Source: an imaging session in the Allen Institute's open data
# A few deep cells in mouse area AM fire when a lone patch of dots vanishes

In this mouse, a few large neurons in the anteromedial visual area (AM) stayed almost silent while a small patch of moving dots was on an otherwise dark screen. When the patch went out, they fired, on hundreds of trials over 51 minutes. When the same patch went out together with a screenful of other dots, they did nothing.

The experiment was built to ask how cortex separates a moving object from a moving background. Once a background appeared, it governed most responsive cells, and also how fast the mouse ran. The cells that liked a lone patch fell quiet. Only a small, separate group fired best when the patch moved against its background.

## The circuit and the experiment

Primary visual cortex (V1) feeds a ring of higher areas. Three of them, the anterolateral (AL), rostrolateral (RL) and anteromedial areas, are usually assigned to the dorsal stream, which serves motion vision and movement. Excitatory neurons in all four areas were imaged together with the calcium indicator GCaMP6f, about 9.5 times a second, in one 135-day-old male mouse. There were 704 cells: 243 in V1, 154 in AL, 182 in RL and 125 in AM.

Each area had an upper plane (155–177 µm down) and a deep one (265–297 µm). Cell bodies in deep AL and deep AM were 17–18 µm across, against 12–13 µm in the other planes. They look like layer 5 pyramidal cells, although the recorded depth is shallow for that layer.

After receptive-field mapping, gratings, and two minutes each of blank and black screen, the mouse saw 2,024 one-second displays of moving dots, half a second apart. These showed a central patch alone (396 trials), a screen-filling background alone (396), or the patch, on a black disc, moving one way inside a background moving another (1,232). The patch was about one-eighth as wide as the background, and only six dot-widths across. Coherence, the share of dots moving together, was 60% or 100%, and occasionally zero. The pupil widened between displays, so the gaps were evidently dark. There was no task or reward. The mouse ran through more than 99% of the dot trials, typically at 17 cm/s.

The areas did not have an equal view of the patch. AL's receptive fields were spread around it, V1's lay about 20° to one side, and AM's were scattered. Below, "activity" means firing inferred from calcium, and cells counted as tuned passed a test at the 1% level. Direction names assume the usual screen layout. All measurements come from this one session.

## Seven AM cells mark the disappearance

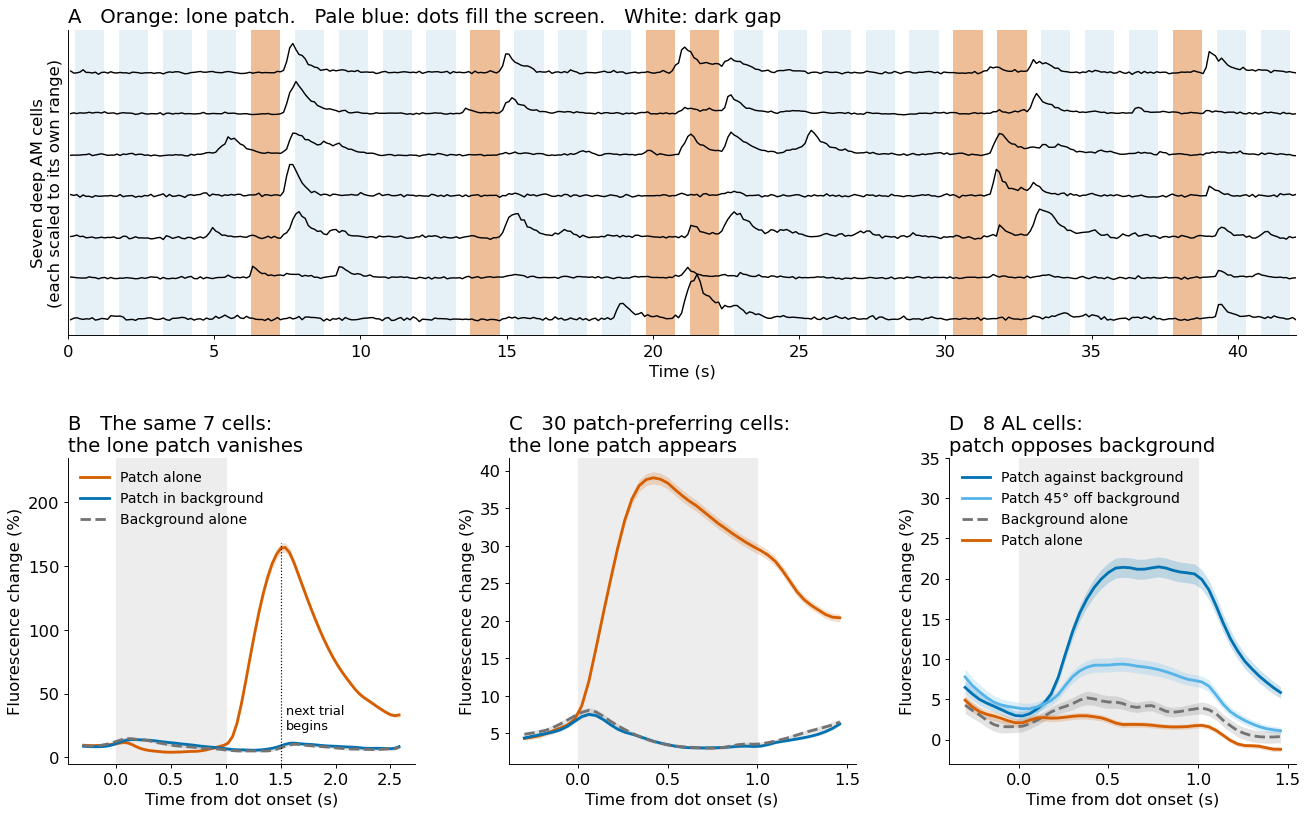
Seven of the 58 deep AM cells began to fire about 0.1 s after a lone patch ended (panels A and B). Their fluorescence rose by an average of 128% of baseline within half a second (27–368% in individual cells). After a patch and background ended together, it fell by 3%. The two most dependable cells responded on 94% and 89% of lone-patch trials. Together the seven flagged 99% of these disappearances, with false alarms on 3% of other trials.

Such cells were rare elsewhere: 9 of the other 646, mostly weak. Deep AM had unusually clear signals, but that does not explain the concentration. Among cells with clear signals, 7 of 36 in deep AM behaved this way, against 4 of 186 elsewhere. The end of the background drove largely different cells, spread across the areas.

The seven cared little about what the patch had been doing. They rose by 121% after incoherent dots and 129% after fully coherent ones, and by 103–159% across the eight directions. They responded to the very first lone patch of the session, so the response was not learned during it, and they weakened by only about a quarter by the end.

The duller explanations fit poorly. The mouse slowed during lone patches, but the response was the same on slower and faster trials (127% and 129%). The typical neighbouring cell changed by less than 1%, and the surrounding tissue brightened only a seventh as much as the seven did. Their trial-to-trial fluctuations were nearly independent (mean correlation 0.04), so they are separate cells. Darkness alone did not drive them: on the steady black screen they were about one-twelfth as active. When two lone patches came in a row, the cells fired after each (130%, then 123%), although the pupil had widened further.

One possible mechanism is rebound. The patch would recruit inhibition onto these cells, which would fire on release. Pyramidal cells in mouse V1 do rebound after interneurons are driven artificially (Shapiro and colleagues, 2025, PMC12369306). Here that is a guess, and gratings shown at the patch's position did not measurably suppress any of the seven. They may instead signal the last light going out for an eye that has begun to adapt to darkness. At the end of a lone patch the pupil had 2.2 times the area it had after a background, so the two endings met the eye in different states. This session cannot separate "an object has gone" from "a dim scene has gone black".

## A background silences the cells that like a lone patch

A different group answered while the patch was on (panel C, where six strong cells supply four-fifths of the response). Thirty cells were at least twice as active for a lone patch as for displays with a background. Fifteen were in AM and twelve in AL. Only two of them also marked the disappearance, and only four were tuned to the patch's direction. In 26, the preference was present within 0.35 s, before running speed had changed. Arrival and departure were therefore carried by largely separate cells.

If these cells detected objects by relative motion, a patch moving against its background should have driven them. It did not. With a background present, the median cell kept 18% of its lone-patch activity. It kept 20% when patch and background moved in opposite directions, and 18% when there was no patch at all. Cells chosen on half the trials were just as suppressed in the other half.

One candidate mechanism is surround suppression that ignores direction. In V1, somatostatin interneurons are known to suppress responses to large stimuli (reviewed in PMC3650670), but no interneurons were recorded here. Light level is another, because a background also brightened the screen. Only 7 of the 22 cells with a mapped receptive field had it on or next to the patch, so some may prefer a dim scene rather than a small object.

## A few AL cells prefer a patch that opposes its background

Relative motion had cells of its own. Twelve cells, eight of them in AL, fired at least twice as much for a patch moving against the background (135–180° apart) as for either alone. They also preferred it to a patch only 45° off, although the disc's edge and the running speed were the same (panel D above). Chance would yield fewer than one such cell. On trials not used to pick them, the AL cells gave 15% of their opposed-motion response to the background alone, 17% to the patch alone and 32% to the 45° difference. The strongest favoured an upward patch in a downward background.

The signal was sparse. The 19 AL cells with receptive fields on or next to the patch gained nothing on average from an embedded patch, and across the sample about as many cells lost activity as gained it. Even so, AL told an opposing patch from a uniform background on 78% of held-out trials, AM on 74% and V1 on 61%, where guessing gives 50%.

A plausible guess is a surround that inhibits when it moves with the centre and assists when it moves against it. Mice, unlike primates, are poor at segmenting figures by opposing motion (Luongo and colleagues, 2023, PMC9981152). That study recorded in V1, RL and the lateromedial area. This session shows that the cue is available in AL and AM, not that the mouse uses it.

## Background direction is widespread, and patch direction is faint

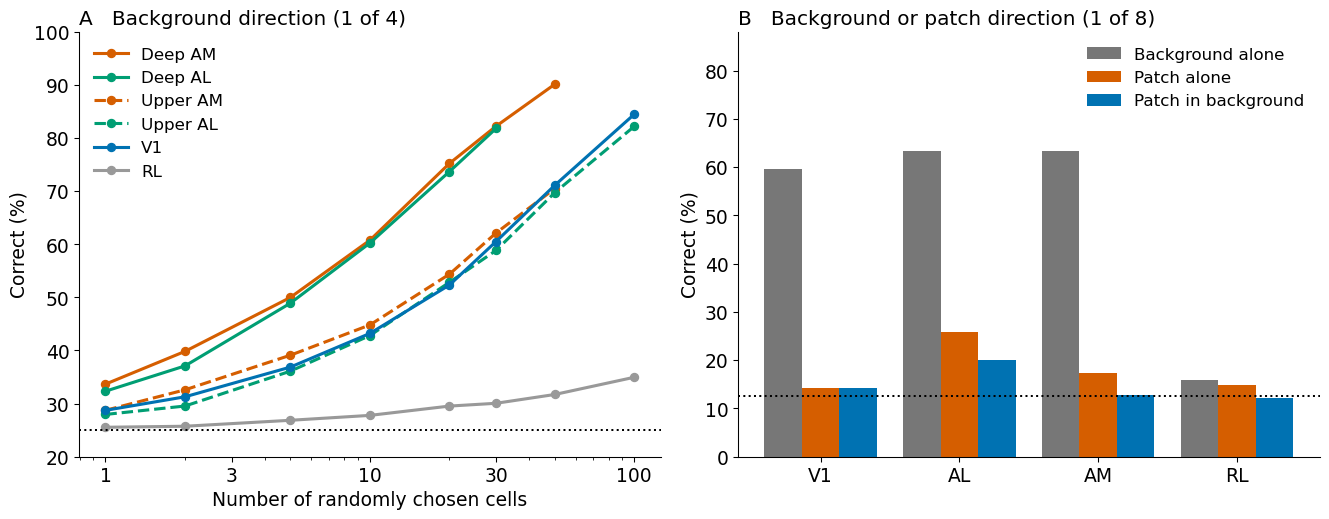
In all, 433 cells distinguished the four main background directions, including 56 of the 58 in deep AM. V1, AL and AM each identified the direction on 94–95% of held-out trials, where guessing gives 25%. Among tuned V1 cells, 72 preferred downward motion and 34 upward. In AM, the commonest preference (42 of 99 tuned cells) was front-to-back motion, the flow that forward running produces.

The large deep cells were the most economical source (panel A). Twenty random cells gave 75% correct in deep AM and 74% in deep AL, against 52–54% in V1 or the upper planes of AL and AM. The deep cells might pool many V1 inputs into a cleaner signal. However, thirty of V1's clearest cells reached 79%, close to the 82% from thirty deep AM cells. Much of the advantage may come from how active and easy to image the large cells are.

The patch's direction was far harder to recover (panel B). With eight alternatives and chance at 12.5%, AL identified a background's direction on 63% of trials, a lone patch's on 26%, and an embedded patch's on 20%. AM managed 17% for a lone patch and was at chance for an embedded one. V1 was near chance, as expected from receptive fields that mostly missed the patch. AL probably did best simply because it was looking at the right place. Even there, 12 of the 19 best-placed cells followed the background's direction and only one followed the embedded patch's.

## Orderly motion quiets V1 but not AM

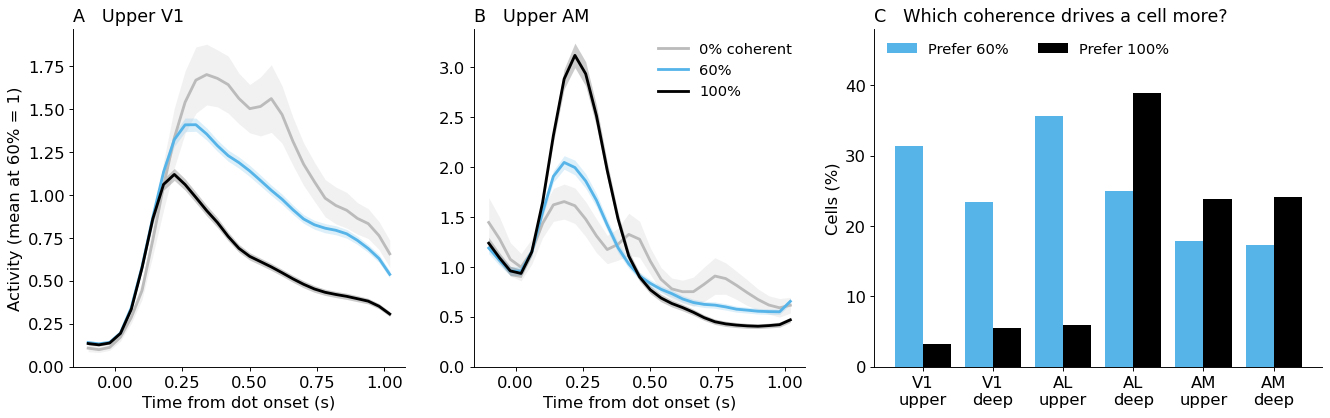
Making the background more coherent reduced activity in V1. Upper V1 was 35% less active at 100% coherence than at 60%, and 47% less active than with incoherent dots. Deep V1 fell by 17% between 60% and 100%, and upper AL by 36%. Across V1, 69 cells preferred the noisier motion and only 10 the cleaner.

The loss took time to develop (panel A). In the first quarter second, upper V1 responded almost equally to 60% and 100% coherence. In the last half second, fully coherent dots evoked only 55% as much activity. The overall reduction held for all four main directions and in both halves of the dot block. It survived allowance for running speed, and pupil area differed by only 3% between the two coherences.

Deep AL and both AM planes showed no such fall. Their cells split both ways (panel C), and a net gain of 10–13% at full coherence rested on three cells or fewer in each plane. The brief early burst in upper AM (panel B) likewise came from three cells. The contrast was firmer at each cell's own best direction. There, raising coherence from 60% to 100% multiplied the median tuned cell's response by about 0.9 in V1, 1.5 in AM and 2.1 in deep AL. In upper AL, 120 µm higher, the factor was 0.7.

Stronger coherence responses in AM than in V1 are known from earlier imaging (PMC7366664). The additions here are the net fall in V1 and the split within AL. Part of the fall is probably simple: noisy dots offer every cell a little of its preferred direction, whereas coherent dots serve only a few. That does not explain why the typical V1 cell gained nothing even at its best direction. The slow onset suggests that uniform motion builds up adaptation or same-direction surround inhibition, which AM and deep AL partly escape.

## The background steers the legs

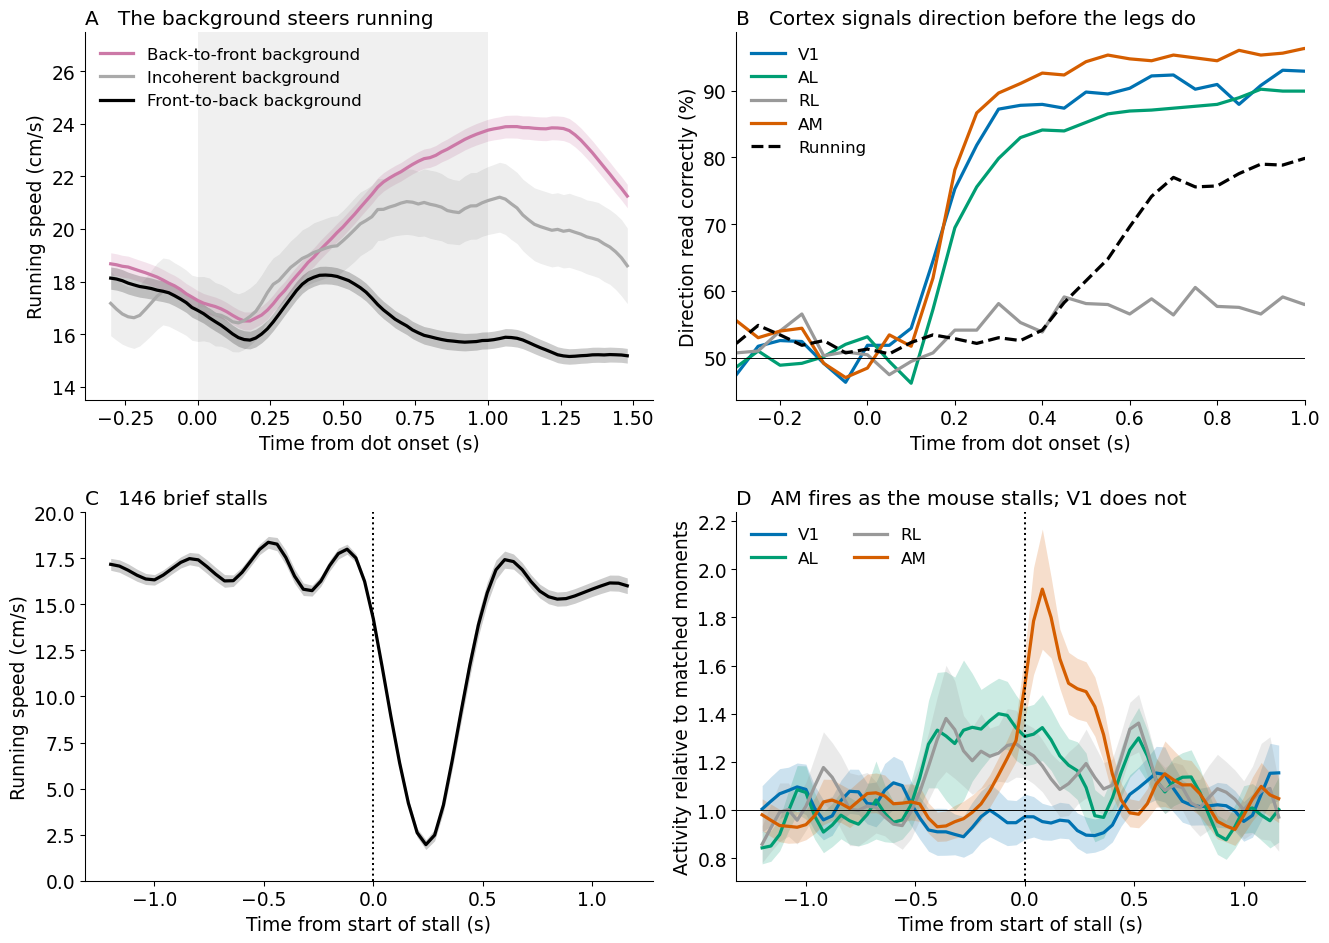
Without any reward, the mouse changed its pace according to the background's direction (panel A). Around the end of a display it ran at 23.4 cm/s if the dots had moved back to front, and 15.7 cm/s if they had moved front to back. Incoherent dots gave an intermediate 20.7 cm/s, and a lone patch 15.5 cm/s. The gap between the two directions was 6.1 cm/s at 60% coherence and 9.2 cm/s at 100%. It was present in every eighth of the dot block, and twice as large in the first eight minutes, when the mouse often sprinted. The patch's direction had no effect.

This is the sign expected of a stabilising reflex: the animal holds back when the world streams backward and speeds up when it seems to be slipping behind. Head-fixed mice are known to turn reflexively with moving dots (PMC5955912), and here the eye also shifted opposite ways for the two directions. The running disc reports only one dimension, so an attempted turn could also appear as a change of speed.

The cortex had the information first (panel B). V1, AL and AM told the two horizontal directions apart on 69–78% of trials by 0.2 s. Running began to diverge at 0.4–0.5 s and reached 70% at 0.6 s. In the first 0.35 s alone, each of the three areas identified one of four directions on 77–79% of trials, so the direction code is not an echo of running.

Coming first does not show control, however. For a given stimulus, a stronger early direction signal did not foretell a larger change in speed (correlations of about 0.04 or less in each area). The reflex may run through subcortical motion pathways, or draw on far more cortical cells than were sampled.

## AM fires when the stride breaks

In the last 41 minutes the mouse stalled briefly 146 times. Its speed dropped from about 17 to 2 cm/s in a quarter of a second and then recovered (panel C). During these stalls the average AM cell was about 65% more active than at the same moment in matching trials (the median cell, 30%), while V1 showed no overall change (panel D). Of 24 cells clearly excited by stalls, 14 were in AM. The burst appeared both with and without a background on the screen, so it does not require a mismatch between running and wide-field flow.

AM gave little warning. Its activity was normal from 0.4 to 0.1 s before the slowdown and peaked about 0.1 s into it. AL and RL rose by roughly 20–35% in that earlier interval, but this effect was less consistent and is only a hint of preparation.

V1 and AM also leaned in opposite directions with speed, mainly during the early sprints. With the stimulus accounted for, 79 V1 cells grew more active as speed rose and 5 grew less active. In AM the counts were 11 and 41. In the steadier last 41 minutes, V1's bias disappeared (12 against 10), while AM's weakened (14 against 28). Earlier in the session, when the mouse sometimes rested, running raised V1 activity 1.8-fold and did not raise AM's.

Running is well known to boost V1. AM's burst may instead reflect a motor or postural signal associated with braking. Brain movement cannot be wholly excluded, but the burst decayed like a calcium signal and was absent from V1 at the same moments.

## The visually unresponsive cells were nearly all in RL

Only 8 of the 522 cells in V1, AL and AM showed no detectable relation to any stimulus. That low figure partly reflects the sensitivity that two thousand trials provide. In RL, 109 of 182 cells (60%) showed none. Only five RL cells had a mappable receptive field, about two being expected by chance. The whole RL sample identified background direction on 38% of trials, no better than running speed alone did (41%).

The RL field was not inactive: as a whole it was 1.8 times as active during running as at rest. But running did not account for its unresponsive cells, only 21 of which tracked speed. Its signals were the weakest of the four areas, yet even among cells with clear signals over a third were unresponsive, against none elsewhere. The front part of RL is known to carry a whisker map (PMC12436497). A reasonable guess is that this field lay near that edge, or represented space beyond the screen. It does not show that RL in general ignores motion.

## What this circuit appears to do

In this running mouse, V1, AL and AM mainly reported the motion of the whole scene, the same variable that adjusted the animal's pace. A few cells, mostly in AL, reported a patch moving against that scene. AM, especially its large deep cells, also carried brief signals of change: a lone patch arriving, a lone patch leaving, a stride breaking. Whether the disappearance cells are concerned with objects or with light remains open. A patch that vanished against a steady grey screen of equal brightness would distinguish the two.

